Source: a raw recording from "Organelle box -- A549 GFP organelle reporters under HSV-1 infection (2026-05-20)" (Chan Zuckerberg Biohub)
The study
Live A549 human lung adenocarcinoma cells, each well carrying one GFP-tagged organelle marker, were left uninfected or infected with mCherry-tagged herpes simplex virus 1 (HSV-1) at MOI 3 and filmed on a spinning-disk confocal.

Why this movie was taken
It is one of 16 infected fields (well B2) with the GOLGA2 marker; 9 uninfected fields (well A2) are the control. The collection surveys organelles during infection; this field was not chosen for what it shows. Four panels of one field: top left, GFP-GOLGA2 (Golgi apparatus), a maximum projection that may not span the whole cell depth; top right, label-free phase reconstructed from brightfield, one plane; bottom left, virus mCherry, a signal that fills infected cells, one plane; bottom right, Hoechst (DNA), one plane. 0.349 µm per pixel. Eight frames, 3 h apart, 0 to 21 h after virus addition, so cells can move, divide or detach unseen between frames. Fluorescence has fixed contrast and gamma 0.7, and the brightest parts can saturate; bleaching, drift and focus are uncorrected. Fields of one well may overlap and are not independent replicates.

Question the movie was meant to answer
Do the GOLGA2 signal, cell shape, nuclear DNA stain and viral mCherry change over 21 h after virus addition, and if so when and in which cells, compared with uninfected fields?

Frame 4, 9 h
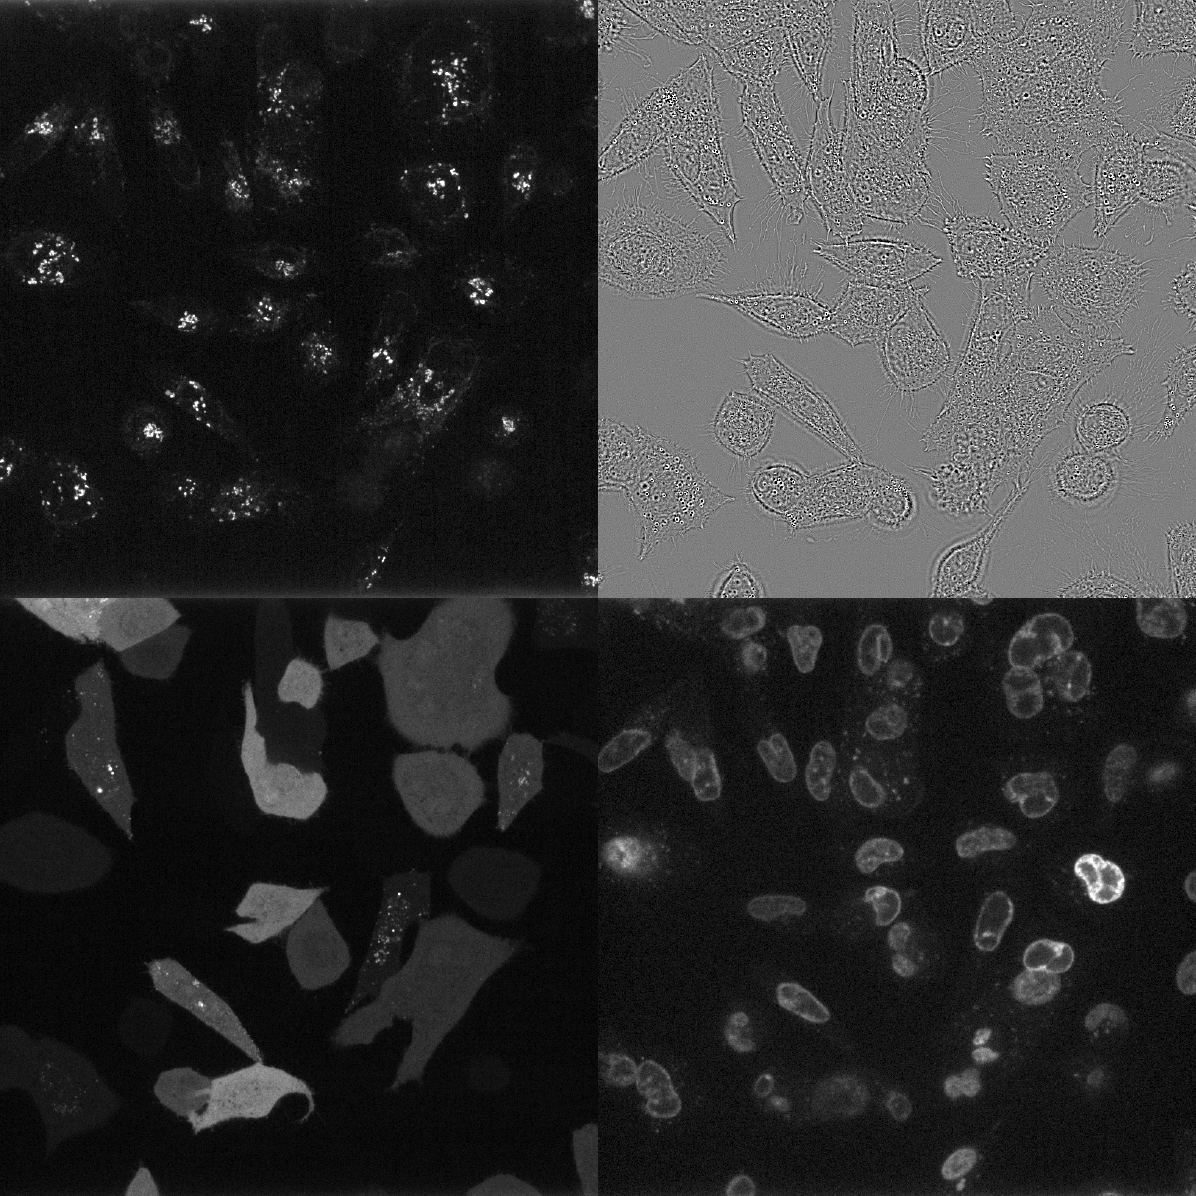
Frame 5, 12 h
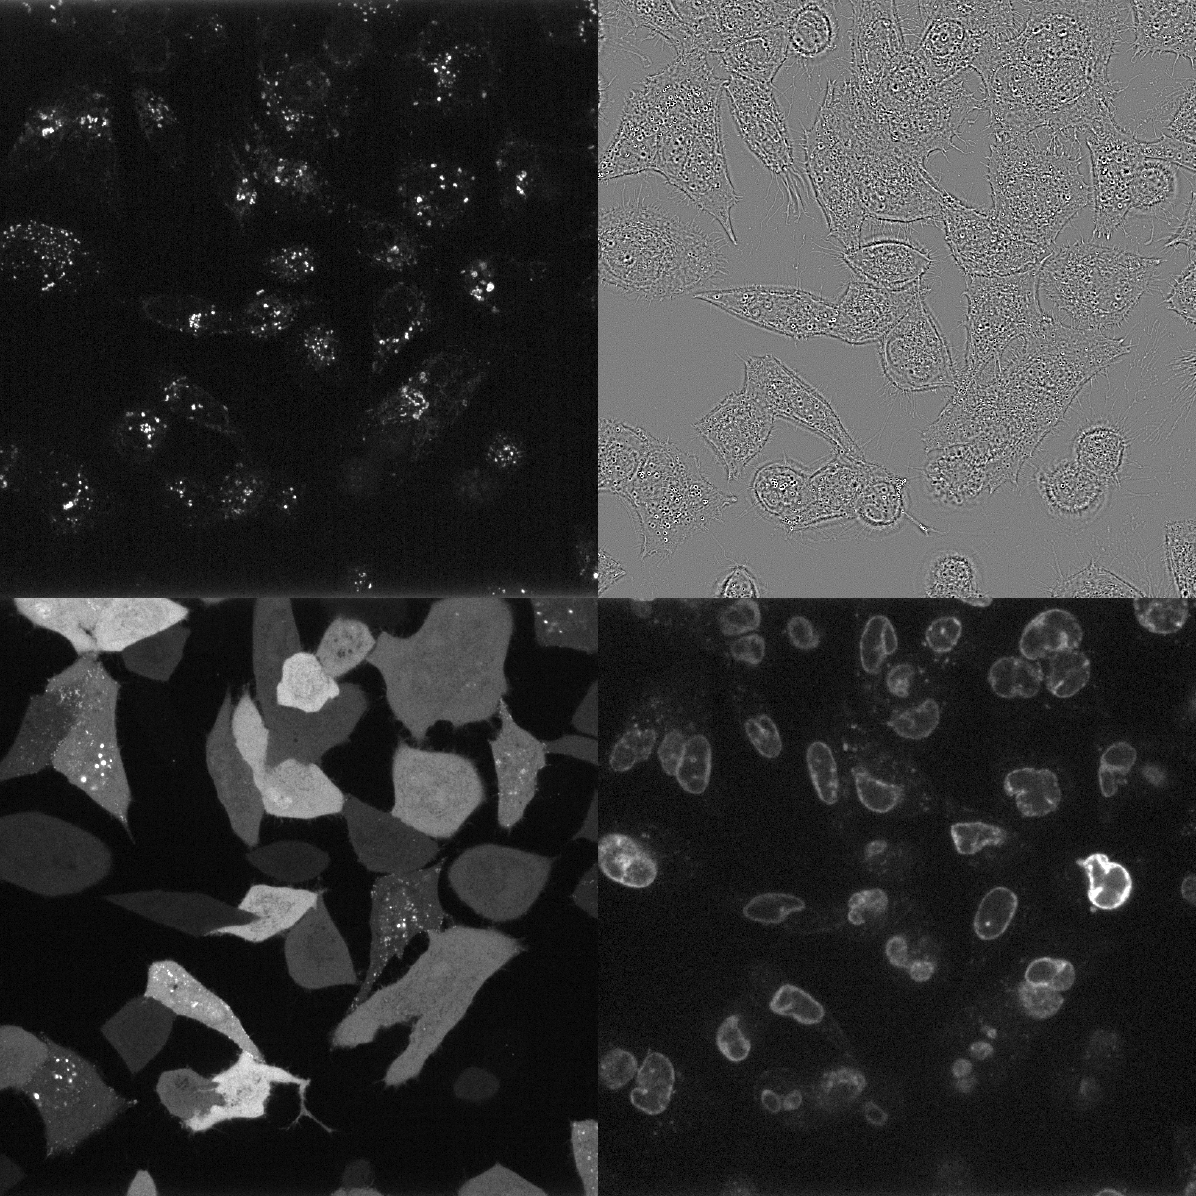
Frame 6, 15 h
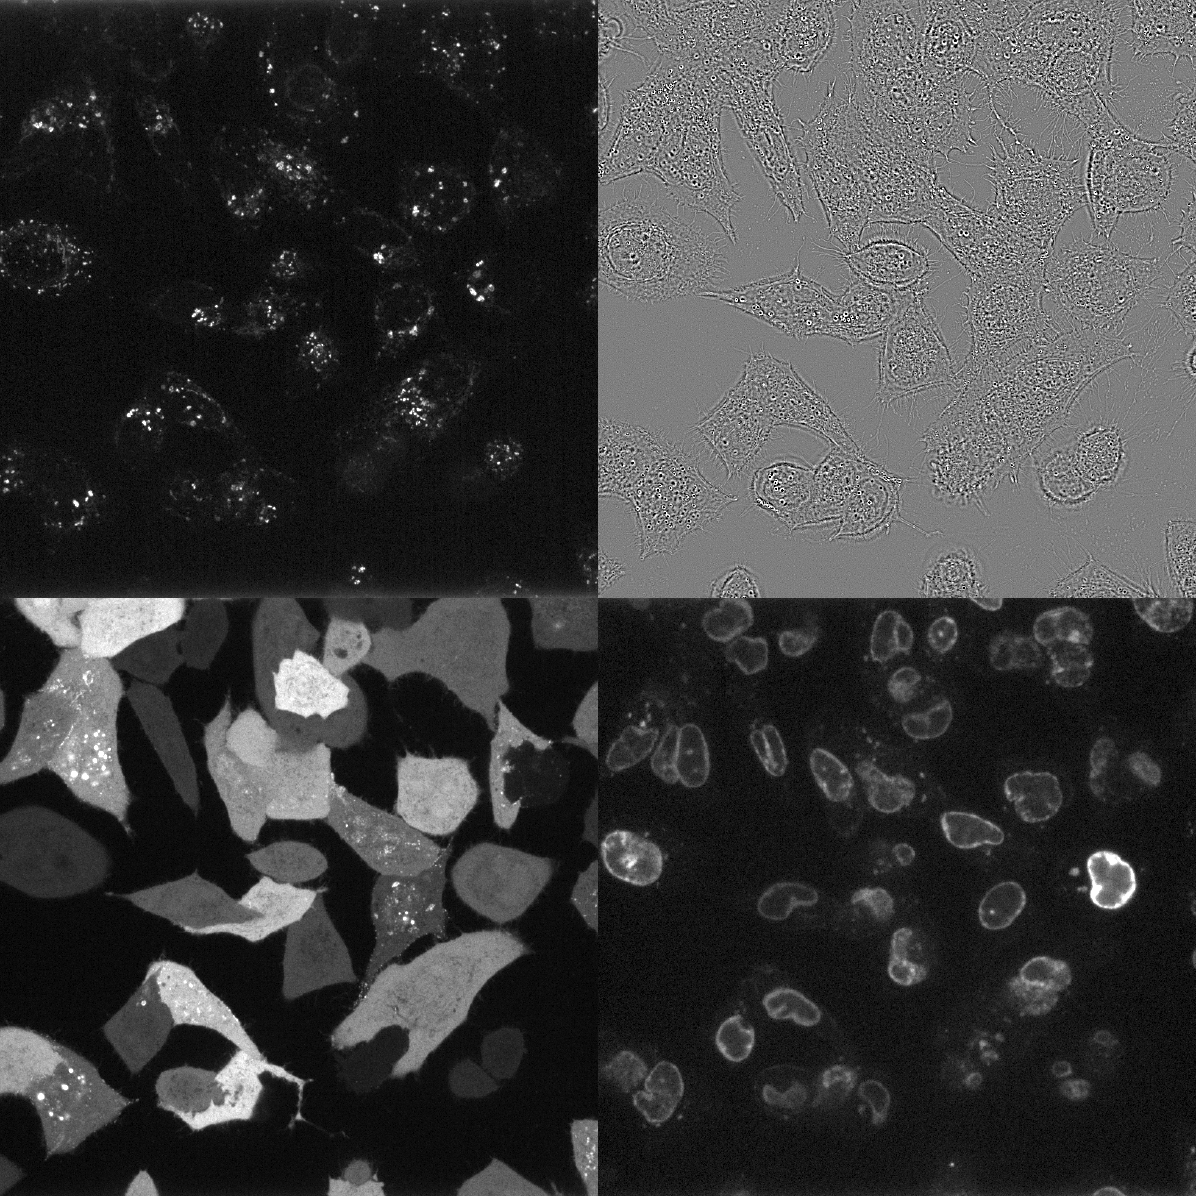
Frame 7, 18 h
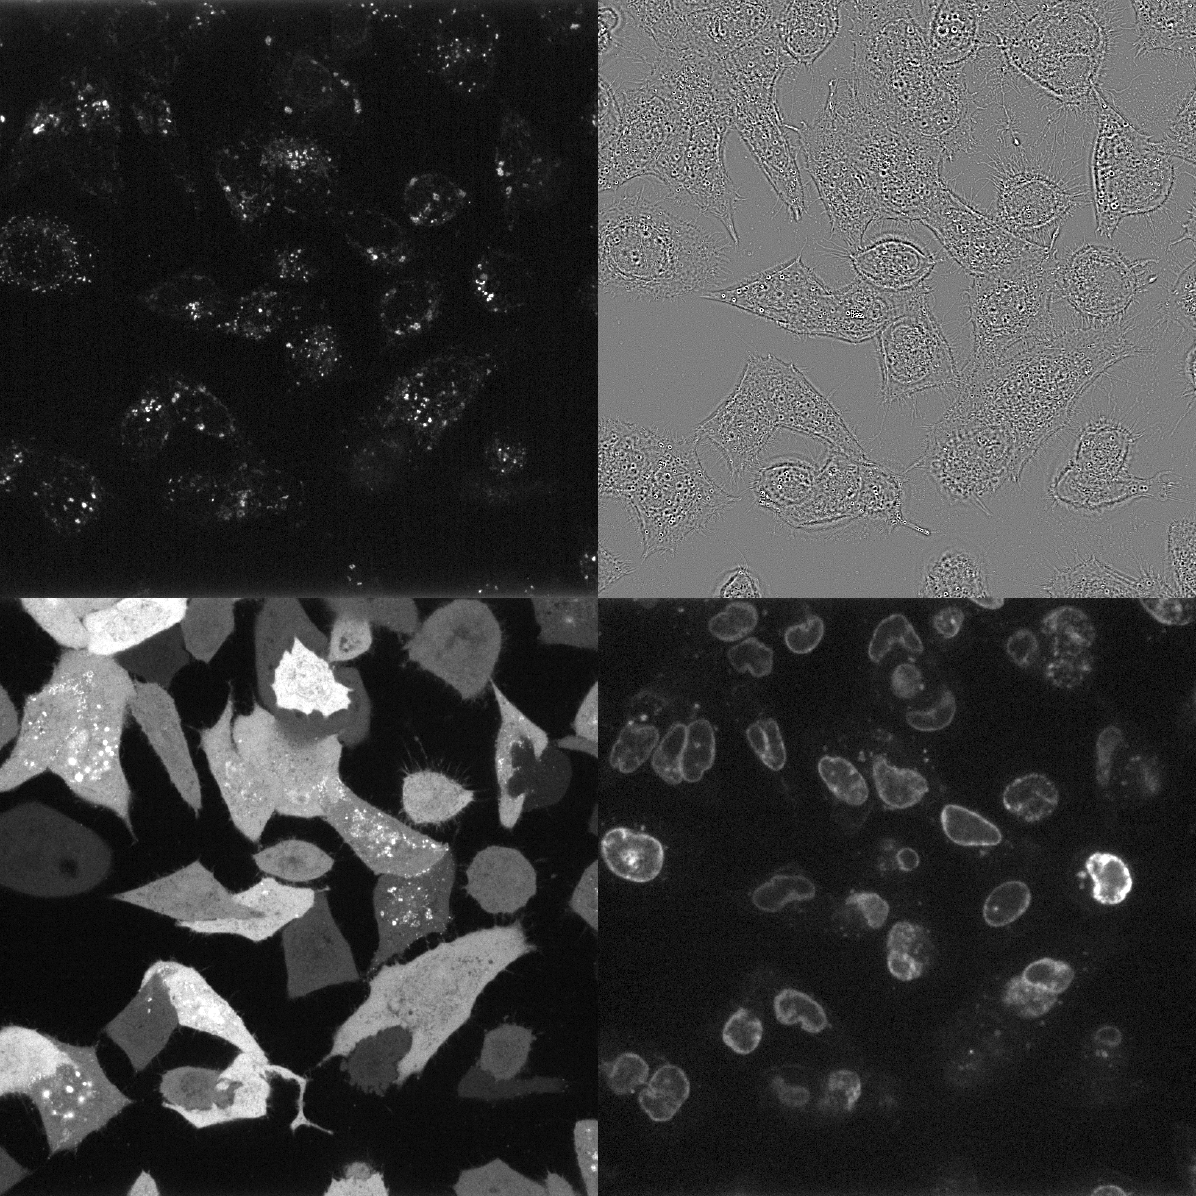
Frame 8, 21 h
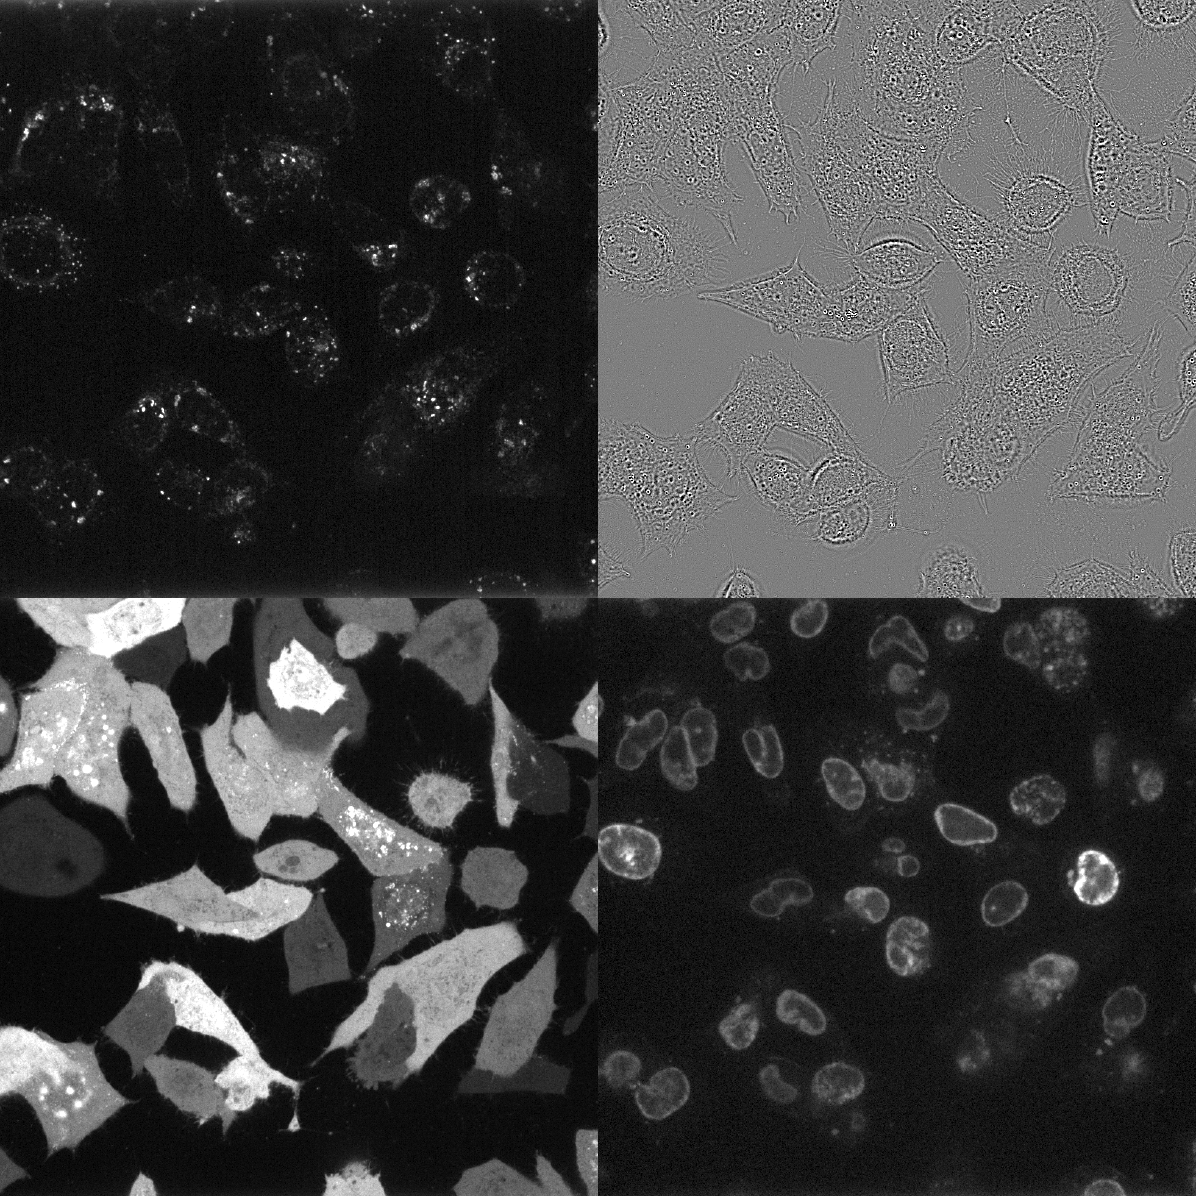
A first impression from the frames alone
A strongly infected cell sits within a dim neighbour's footprint for hours without sharing mCherry. Seen: at 9 h a small, moderately bright cell adjoins a faint, larger one. From 12 to 21 h it becomes one of the brightest cells in the field and takes on a jagged, spiky edge. Most of its outline is bordered by the dim cell, whose mCherry stays low. The notes do not discuss this pair. Inference: the bright cell may have climbed onto the dim cell, pressed into it, or been partly taken into it (cell-in-cell, entosis-like). Loss of matrix adhesion is known to favour entosis, and cells here are losing adhesion. The sharp mCherry step argues against fusion despite very broad apparent contact, so contact alone does not mix cytoplasm. A single plane with some axial blur cannot separate these options.

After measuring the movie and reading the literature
Bright infected cell ringed by dim neighbours, unmixed
In one place in one film, a strongly infected cell becomes ringed by dimmer cytoplasm for about twelve hours without sharing its red viral signal; the dim "cell" began as two cells that may have merged, and lying over or against them is more likely than being swallowed, though the film cannot prove it.

Said first: the two deciding tests cannot be run. Enclosure needs an mCherry or membrane stack, and mCherry is one slice. Fusion needs a membrane or mixing test; the substitute I ran, a search for a seam between the dim cells, failed its positive control.

What is seen, in one event: at 6 h a small, rounded, GOLGA2-poor A549 cell sits between two others, each with its own nucleus and compact Golgi. Only the small cell is already mCherry-positive, so it is ahead in reporter expression. From 9 to 21 h it brightens, spreads from about 190 to 410-440 µm2 and gains a jagged edge. Dim cytoplasm borders 82-90 % of its outline at 9-15 h and 98-100 % at 18-21 h. It stays about 5-13 times brighter than the dim cytoplasm until 15 h, after which saturation hides the ratio. The dim area is not glare: it has its own edge, plateau and nuclei. The first reader's pattern and the lack of mixing with the bright cell are therefore real.

The missed point is that the dim "cell" was two cells. They share one mCherry level from 9 h, a match found in 1.9 % of 210 hand-picked pairs. That suggests fusion but does not prove it. Two cells just below also reach equal mCherry and keep a seam. My seam test gave 96-98 % continuity for the dim pair, but also 98-110 % for pairs with visible partial seams. Golgi fragments between the nuclei come from a maximum projection and could be stacked. One B_2_8 pair loses its seam between 9 and 12 h. I put fusion at about 50 %.

Enclosure is less likely, about 12 %. The late ring is complete and the lower nucleus is concave, as in entosis. Against it, the ring was open for hours, no vacuole is resolved, the bright cell spreads and grows spikes, the upper nucleus was bent beforehand, and kidney-shaped and lobed nuclei also occur in an uninfected field. Sharp brightness steps between overlapping or touching cells occur in 4 of 4 infected fields, while the full ring occurs in 1 of 4. Overlap or wrapping (about 75 %) is an inference; cause and mechanism are untested, and uninfected fields cannot show infection-specificity because they lack mCherry.

There is no source paper. HSV-1 fusion and entosis are well known; searches found no HSV-1 cell-in-cell report. This is a modest, single-case curiosity.

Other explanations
1) Cell-in-cell (entosis-like), about 12 %. For: complete ring at 18-21 h; lower dim nucleus concave toward the bright cell (solidity 0.89, 0.91, 0.90, 0.78, 0.84 from 9 to 21 h, so not a steady trend). Against: open edge at 9-15 h, spreading and spiky outline, no vacuole resolved, upper nucleus kidney-shaped before the ring; kidney-shaped and lobed nuclei also in uninfected A_2_3.
2) Purely side-by-side wrapping in one plane, about 20 % (inside the 75 %). For: nuclei mostly excluded from the bright footprint. Against: the bright mask covers 16-23 % of the lower dim nucleus at 15-21 h, but channels may be at different planes.
3) Two dim cells still separate at matched mCherry, about 50 %: overlapping cells need show no dark seam, and the seam test could not exclude it.
4) Glare from the bright cell as the dim area, under 2 %.
5) Bright cell fused with the dim one, under 3 %: the step lasts 12 h.

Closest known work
Nearest: PMC8534218 (opened in passages): entosis gives a stretched host, giant vacuole and crescent host nucleus; mentions Epstein-Barr "in-cell infection". Same: ringed cell, concave nucleus. Differs: no vacuole resolved here; no HSV-1 in the passages read.
PMC5962101 (opened in passages): HSV-1 fusion through mutations in four viral genes, or wild-type virus with salubrinal. Differs: no live pair or unfused third cell in the passages read.
PMC13556964 (opened in passages): review of syncytium-forming HSV-1; no such geometry in the passages read.
PMC5505699 (opened in passages): adherent entosis driven by mitotic rounding; there the inner cell rounds, here it spreads.
PMC12524069, PMC11059358: abstracts only.
Left as new: only this one unexplained arrangement in an HSV-1-infected culture.

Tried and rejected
Glare as source of the dim area: rejected. One dim host cell from the start: rejected, two cells at 6 h. Enclosure throughout: rejected at 9-15 h. Equal mCherry as proof of fusion: rejected. Seam path test: failed on visible seams, so not used as proof of fusion; 15 and 18 h uninformative. Automatic ring search: finds the main case but also edge and halo cases, so not used as a rate. Overlaps at 9, 12 and 18 h of the bright mask with the upper nucleus are a segmentation merge with the bright cell's own nucleus and were not used. Ratios at 18-21 h not interpreted (saturation). Projection and excerpting: GFP is a maximum projection, so Golgi fragments lying "between" the dim nuclei may be stacked from different heights; 3 h gaps hide when and how the cells met or merged; the mCherry is one slice, so projection does not make the ring, but axial blur or overlap could.

